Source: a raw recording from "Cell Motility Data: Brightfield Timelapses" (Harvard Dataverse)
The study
Human lung fibroblasts (CCL-151) were embedded in 3D light-crosslinked PEG-peptide hydrogels carrying the RGDS adhesion peptide, with 0 or 10 mM of a self-assembling collagen-mimetic peptide linker (CMP1a), to test how the matrix affects cell motility. Cell type, gel make-up and culture details are inferred from the authors' matching 2024 paper; the files give only day and peptide dose.

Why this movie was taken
It is one recording of a set (three gels per condition, two fields per gel, one session) made to compare motility between gels. This is the 0 mM control, gel 2, field 2, at 37 C and 5% CO2. Grey is transmitted light (laser-scanned brightfield, 10x/0.3); there is no fluorescent marker. 25 frames, 30 min apart, cover 0 to 12 h, about 24 to 36 h after encapsulation. No stimulus is recorded. 1.248 µm per pixel; the field is 639 µm wide. One fixed focal plane was taken from a z-stack, so cells above or below it are blurred. Drift is uncorrected: an estimated net 5 µm right and 85 µm up, in steps up to about 25 µm. Shared motion is gel or stage drift, not migration. Focus and background brightness can also change. It was not chosen for what it shows and may be uneventful.

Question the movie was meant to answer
Do fibroblasts in the gel without collagen-mimetic peptide change shape or position over 12 h, beyond the shared drift, and how?

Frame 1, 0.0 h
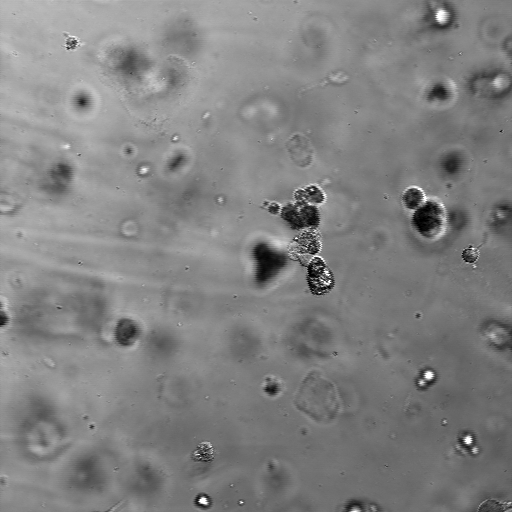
These are human lung fibroblasts locked inside a synthetic PEG-peptide mesh, about a day after encapsulation. To spread, a fibroblast grips the mesh's RGDS peptides through integrins, pushes out actin-driven protrusions and pulls on them with actomyosin. In crosslinked gels generally, the mesh is much finer than a cell, so a cell body advances only if proteases cut the crosslinks or it finds a defect. This control gel lacks the collagen-mimetic linker, so the recording tests how far adhesion and matrix remodelling alone let cells reshape or move in 12 h.

At the start most cells remain compact and rounded, as if still confined by the gel. A chain of touching round and granular cells occupies the centre, with a tight pair to its right; whether they divided, aggregated or were encapsulated as clumps cannot be told. Few cells are polarised: one small body above the cluster trails a thin, beaded process, and a rounded cell beyond the pair carries a fine filament, either protrusions or retraction remnants. Coarse granularity and pale, low-contrast ovals probably mark stressed or dying cells and ghosts, though without a viability marker this is a guess. Blurred bodies are cells at other depths, whose shapes cannot be judged.

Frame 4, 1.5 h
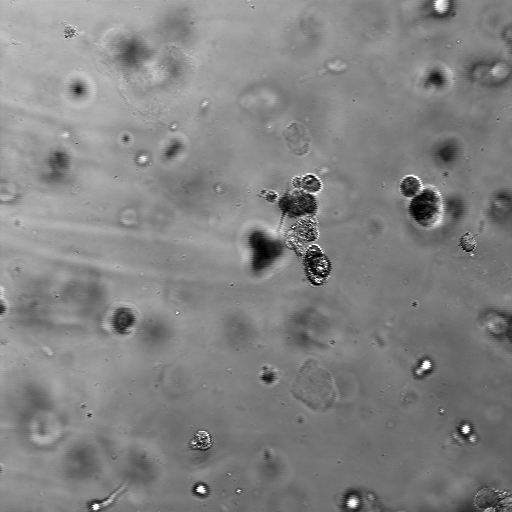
One cell in the central chain has begun to protrude. The dark, two-lobed body has no process on its lower flank at first, shows a short spike by 1.0 h, and by 1.5 h has a thin, straight process roughly 25 µm long, reaching toward the blurred neighbour. A finer spike also appears on its upper side. The cleft between its lobes becomes less distinct, so it may be spreading, or two cells may be pressing together. Growth of about 10 µm in the last half hour fits actin polymerisation pushing a slender extension, probably anchored by integrins on RGDS. In related degradable PEG gels the mesh is only tens of nanometres, and migration depends on proteolysis [PMC3857815]. Even a process this thin therefore probably needs local crosslink cutting or an existing defect, though far less of either than the cell body would. Contact with the neighbour is unproven, since the two lie at different depths.

No cell body clearly migrates: the chain, right-hand pair and pale ovals shift together by about 15 µm with the gel. That drift also brings into view a small, bright-headed cell with a long tail near the lower edge, already polarised.

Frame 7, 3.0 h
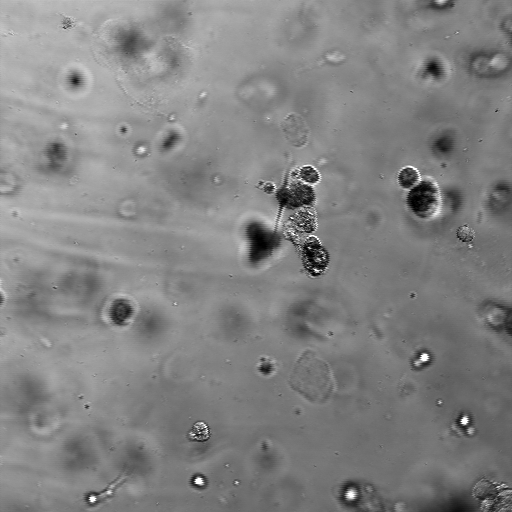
The protruding cell in the central chain is becoming bipolar: it now extends processes from opposite ends, the first step toward a fibroblast's spindle shape. Its lower process lengthens from about 25 to 40 µm and overlaps the edge of the blurred neighbour, while the short upper spike becomes a thicker process about 45 µm long, passing the small round cell and fading toward the pale oval. The two lie nearly on one line, so actin growth at each end is probably balanced by actomyosin tension through the body. Pulling both ways would stretch the cell without moving it.

Both processes arise from the left lobe, which is now darker and more distinct from the granular right lobe. This favours two touching cells, one elongating, over the single spreading cell I considered earlier.

Cell bodies still do not clearly migrate: the chain, right-hand pair and pale ovals share about 11 µm of drift. The filament on the rounded cell beyond the pair has faded, by retraction or by leaving focus.

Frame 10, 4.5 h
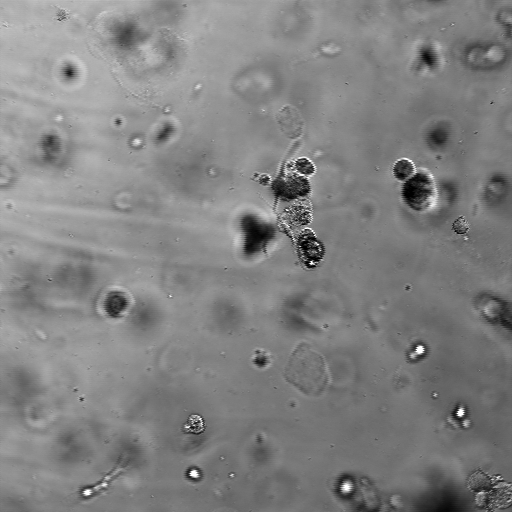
The bipolar cell in the central chain is now committing unevenly to its two ends: the upper end changes branch and strengthens, while the lower one extends, then loses its straight course. The lower process grows from about 40 to roughly 85 µm by 4.0 h, passing beyond the far edge of the blurred neighbour, so it does not stop there. By 4.5 h it is kinked near the granular cell, with a short curved segment left beside the neighbour and a fine side filament near the bend. A tip losing its integrin grip would release tension and let the process slacken or be pulled back, though bending out of the focal plane could look similar.

At 3.5 h the upper end shows two tips: the straight one seen before and a new one curving toward the pale oval. The straight tip is gone by 4.0 h, and the curved branch becomes broader and more sharply outlined, reaching about 55 µm. Selection of one branch fits sustained actin-driven growth where grip or passage is better, but attachment to the oval is unproven.

The pale lobe flanking the granular cell also draws out a fine strand, about 30 µm long by 4.5 h, along the lowest chain cell, so a second, paler cell is probably protruding. The bipolar cell's body has not advanced relative to the chain. The other cells mainly share about 11 µm of drift, so protrusion still outpaces migration.

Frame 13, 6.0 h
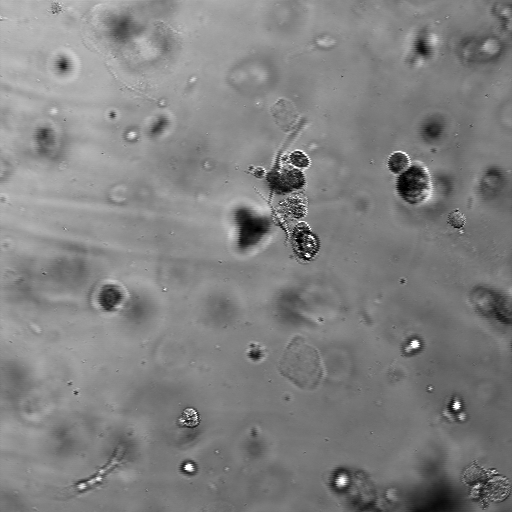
The bipolar cell is becoming polarised toward its upper end: that process keeps growing while the lower one fails and only partly returns. The upper process lengthens from about 57 to 75 µm, mostly after 5.0 h, and now runs past the pale oval's edge. The oval is therefore not its endpoint, and growth through the gel by actin polymerisation with new RGDS grip fits better than attachment there.

The lower process is straight again at 5.0 h, reaching the blurred neighbour, but disappears by 5.5 h and is back by 6.0 h as a roughly 20 µm stub. This suggests weak adhesion with repeated retraction and probing, though movement out of the focal plane could also hide it. The fine side filament persists while the process is gone, so it is not part of it. It leads into the pale lobe beside the granular cell, from which the strand along the lowest chain cell grows from about 30 to 40 µm. Filament and strand are therefore probably the two ends of a second, thin and pale bipolar cell.

The dark cell's body still shares the chain's drift of about 11 µm, so polarity has not yet become migration.

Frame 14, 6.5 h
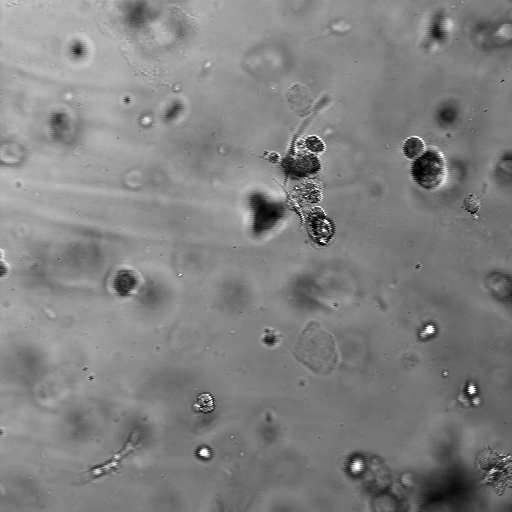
The bipolar cell keeps investing in its upper end, which looks like a leading protrusion, while its body stays in place. After allowing for drift, the upper process lengthens from about 75 to 87 µm, so its tip advances roughly 10 µm in this half hour. The far end now looks thicker and darker than the paler shaft behind it. Actin assembly and new integrin contacts with RGDS may be widening the tip, or cytoplasm may be flowing into it. However, the tip turning deeper or shallower through the focal plane could also give this contrast.

The lower stub remains at about 20 µm and does not regrow, which fits the asymmetry seen before. The dark body keeps its spacing to the small round cells beside it, so no pulling force has yet carried it forward, probably because the mesh still confines it.

The chain, pair and tailed cell all share a larger drift of about 27 µm, which is not migration.

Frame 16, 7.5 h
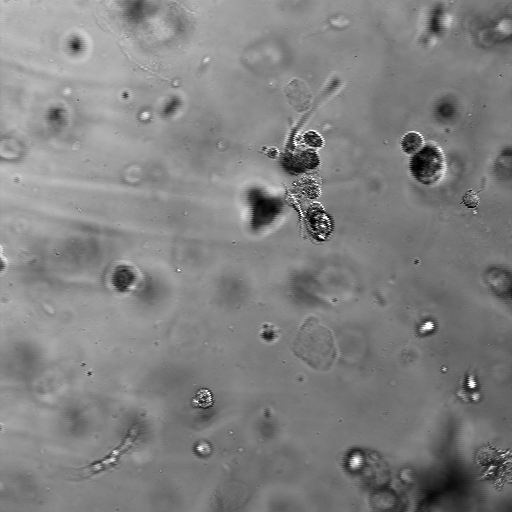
The bipolar cell is becoming effectively one-sided: it extends its leading process while its rear process disappears. After allowing for drift, the upper process lengthens from about 87 to 107 µm and keeps its dark, thick tip through both half-hours. Continued actin assembly with fresh RGDS grip, fed by cytoplasm moving forward, would fit. A thin spur near its base at 7.5 h lies on the course of the straight branch lost at 4.0 h, so the cell may be probing that path again.

The lower stub thins by 7.0 h and is gone by 7.5 h, probably as rear adhesions let go, although a slight focus shift could hide so fine a process. Losing rear grip should free the body to follow, yet it shows no clear advance along the chain, so confinement by the mesh probably still holds it. The pale cell beside the granular one becomes one-sided too: its upper side filament shortens while its strand along the lowest chain cell grows from about 40 to 55 µm.

Elsewhere, the bright, rounded cell near the side border below the pair begins to taper upward. A blurred dark lobe below it pushes further out of the dense mass at the lower border; this could be an advancing cell, though so far out of focus its outline is uncertain. The filament on the rounded cell beyond the pair is clear again, so its earlier fading was more likely defocus than retraction. Shared drift is about 6 µm.

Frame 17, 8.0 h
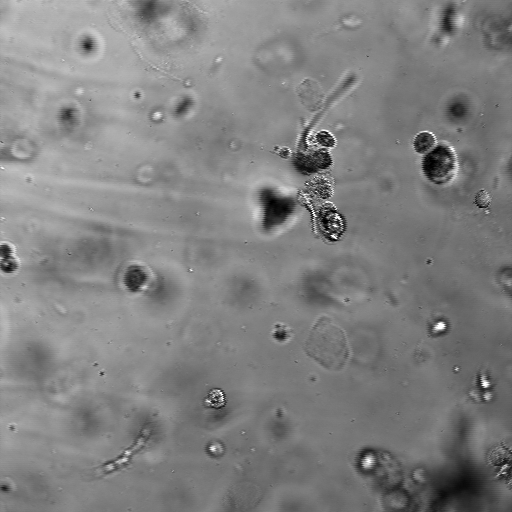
The bipolar cell, now one-sided, keeps extending its leading process, but more slowly, and its body still does not follow. After allowing for drift, the tip gains roughly 6 µm in this half hour, to about 114 µm, against about 10 µm per half hour before; a difference this small could be measurement error or a change in tilt. The dark, thick segment behind the tip persists and looks slightly longer, as expected if actin assembly and new RGDS contacts continue while cytoplasm moves forward, though depth could contribute.

The thin spur near the process base persists, which supports a side branch over a momentary focus effect. The rear process has not regrown, so the cell remains one-sided. Its dark body keeps its spacing to the small round neighbours, probably because the mesh, or the nucleus within it, resists passage.

The pale cell's side filament, already short, is now gone, while its strand along the lowest chain cell looks thicker and brighter. Loss at one end with strengthening at the other fits retraction and polarisation better than flickering focus. The filament beyond the pair has faded again, which focus explains most simply. The tailed cell and pair keep their shapes, sharing about 16 µm of drift.

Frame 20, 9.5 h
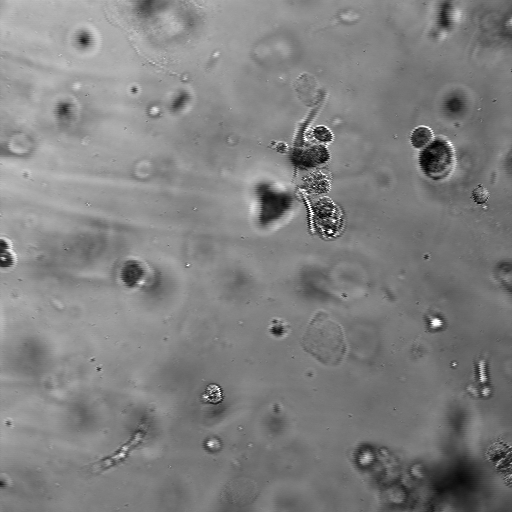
The polarised cell suddenly loses its long leading process and sends out its rear one again. After allowing for drift, the upper process stays near its full length, about 115 µm, until 8.5 h, then shortens to roughly 70 µm by 9.0 h, at least four times faster than it grew. The thick, dark tip goes with it. Failed grip on RGDS at the tip, letting actomyosin reel the process in, fits best. Defocus is less likely because neighbouring cells stay equally sharp across that step. By 9.5 h the process has regrown to about 80 µm, with a broader shaft bent where the spur stood; retracting cytoplasm may have filled it.

A fine lower process reappears by 9.0 h and reaches about 25 µm by 9.5 h. Its return as the front collapses suggests the two ends compete for tension or actin, and makes the one-sided polarity reversible. The body keeps its place in the chain, so the long protrusion produced no net migration.

Other cells also change. The lowest chain cell abruptly loses its dark inner crescent by 8.5 h and its textured area grows by about 10%, perhaps swelling, stress or a turn in depth. The border cell below the pair stretches from a teardrop into a rod, its tip advancing about 15 µm. At 9.5 h a faint streaked edge reaches out below the blurred cell at the upper corner. Shared drift is about 7 µm.

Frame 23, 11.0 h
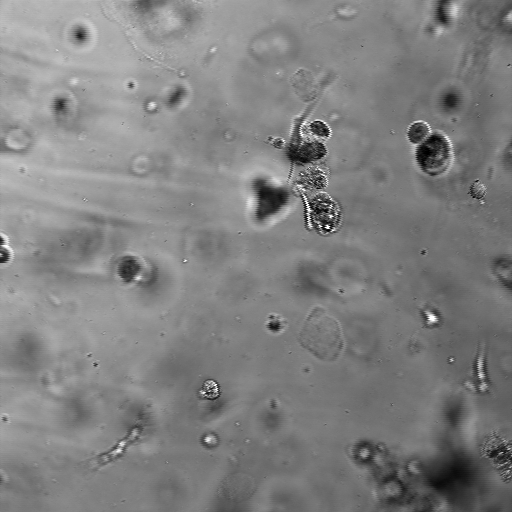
The polarised cell rebuilds its leading process while keeping the rear one, so it is bipolar again rather than one-sided. After allowing for drift, the upper process lengthens gradually from about 80 to 105 µm, past the pale oval and close to its length before the collapse. At roughly 8 µm per half hour, this is similar to its earlier growth, which fits renewed actin assembly and RGDS grip. It probably follows the path it opened before. By 11.0 h its end is broad again but paler and more blurred than before, so it may hold less cytoplasm or lie out of focus.

The lower process persists at about 25 µm as a straight filament. Its survival while the front regrows weakens my idea that the ends strictly compete. The body still holds its place in the chain, as if the mesh confines it.

Above the right-hand pair, an out-of-focus cell stretches out: its streaked form, beginning beside the corner cell, lengthens by about 30 µm toward the dark, blurred body. This looks like a protruding or advancing cell, though its depth is unknown. Near the side border below the pair, the slender cell's tapered tip gains only about 5 µm more. Shared drift is about 7 µm.

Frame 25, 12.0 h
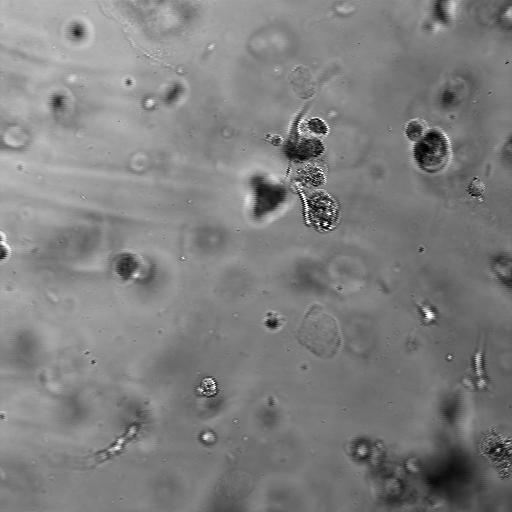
The out-of-focus cell above the right-hand pair draws in and moves bodily, the largest displacement beyond drift so far. Its long, streaked form spans the gap from the corner cell at 11.0 h, has left that cell and shortened by 11.5 h, and by 12.0 h is a compact oval overlapping the dark, blurred body, its centre roughly 40 µm closer. Having first reached out and then withdrawn its far end, it probably migrated: elongation, body translocation and rear release are how dermal fibroblasts move in degradable PEG gels [PMC3857815]. Rounding before division, or a tilt in depth, could contribute; contact with the dark body is unproven.

The bipolar cell extends its leading process from about 105 to 115 µm, regaining its pre-collapse length. The bend near its base smooths into a broader curve, as tension or cytoplasmic filling might produce, while the tip fades, probably leaving focus. The rear filament stays near 25 µm and the body holds its place. Through 12 h, this cell thus reshapes repeatedly without net migration. Shared drift is about 4 µm.

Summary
Lung fibroblasts in this gel can grip RGDS through integrins, push out processes by actin assembly and pull with actomyosin. In related PEG gels the mesh is far finer than a cell and migration needs proteolysis [PMC3857815], so thin processes probably open or find a way before the body can follow. In the central chain, a compact cell sprouts at about 1.0 h and has processes at opposite ends by 3.0 h. Its upper end switches to a new branch at 3.5–4.0 h and reaches about 115 µm by 8.0–8.5 h, while the lower one extends, fails and disappears by 7.5 h. The upper process then shortens to about 70 µm within 30 min, at 9.0 h, and regrows to about 115 µm by 12.0 h, with a short lower process restored. The cell body keeps its place throughout. A bright, rounded cell near the side border, below the right-hand pair, becomes a slender spindle about 60 µm long, mainly between 8.0 and 11.0 h. Above the pair, an out-of-focus cell reaches out from 9.5 h and moves bodily by 12.0 h. Most other cells stay rounded, from confinement, poor health or both.

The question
Partly answered. Some fibroblasts clearly change shape: the chain cell (0.0, 4.5, 6.5, 9.5 and 12.0 h), the border cell (7.5, 9.5 and 12.0 h) and probably a thin, pale cell beside the granular one (3.5, 7.5 and 9.0 h). The chain cell does not migrate: its body holds its spacing to the right-hand pair within a few micrometres, while both are carried about 85 µm by drift. Net movement is probable for the streaked cell above the pair, whose centre shifts about 40 µm between 11.0 and 12.0 h. It is only suggestive for a blurred lobe leaving the dense mass at the lower border (about 30 µm, 6.0–9.0 h) and for a blurred body closing its gap to the single round cell on the opposite side by about 13 µm by 9.5 h; depth changes could contribute to all three. One focal plane, unknown viability and no peptide-containing gel here prevent a population estimate or a peptide comparison. The same gel's other field holds many more spindle-shaped cells, so this field need not be typical.

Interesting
1. The chain cell's process collapses at least four times faster than it grew, then regrows along much the same course. Fibroblasts in collagen also extend and retract processes on the spot, loading the matrix without travelling [PMC2764386]. Here it may reuse a track it opened or softened. I am fairly sure of the collapse, unsure of the track. Test: image actin and embedded beads in 3D, with protease or myosin inhibitors.

2. A strand, about 50 µm long, grows along the lowest chain cell; it is absent at 0.0 h, emerges from the pale lobe beside the granular cell from 3.5 h and is prominent by 9.0 h. A fine filament at the opposite end of that lobe is lost by 8.0 h as the strand strengthens. This favours a separate thin cell that polarises, over a remnant of the kinked lower process. Its growth is clear, its identity is not. Test: mosaic membrane labelling with a viability dye.

3. The streaked cell first stretches toward the dark, blurred body (9.5–11.0 h), then leaves the corner cell and compacts beside that body (11.5–12.0 h). Reach, translocation and rear release in that order look like migration, while the sharper chain cell never completes the cycle. It may have found a softer or already opened path. Confidence is moderate, because it is out of focus. Test: nuclear and membrane labels in z-stacks.

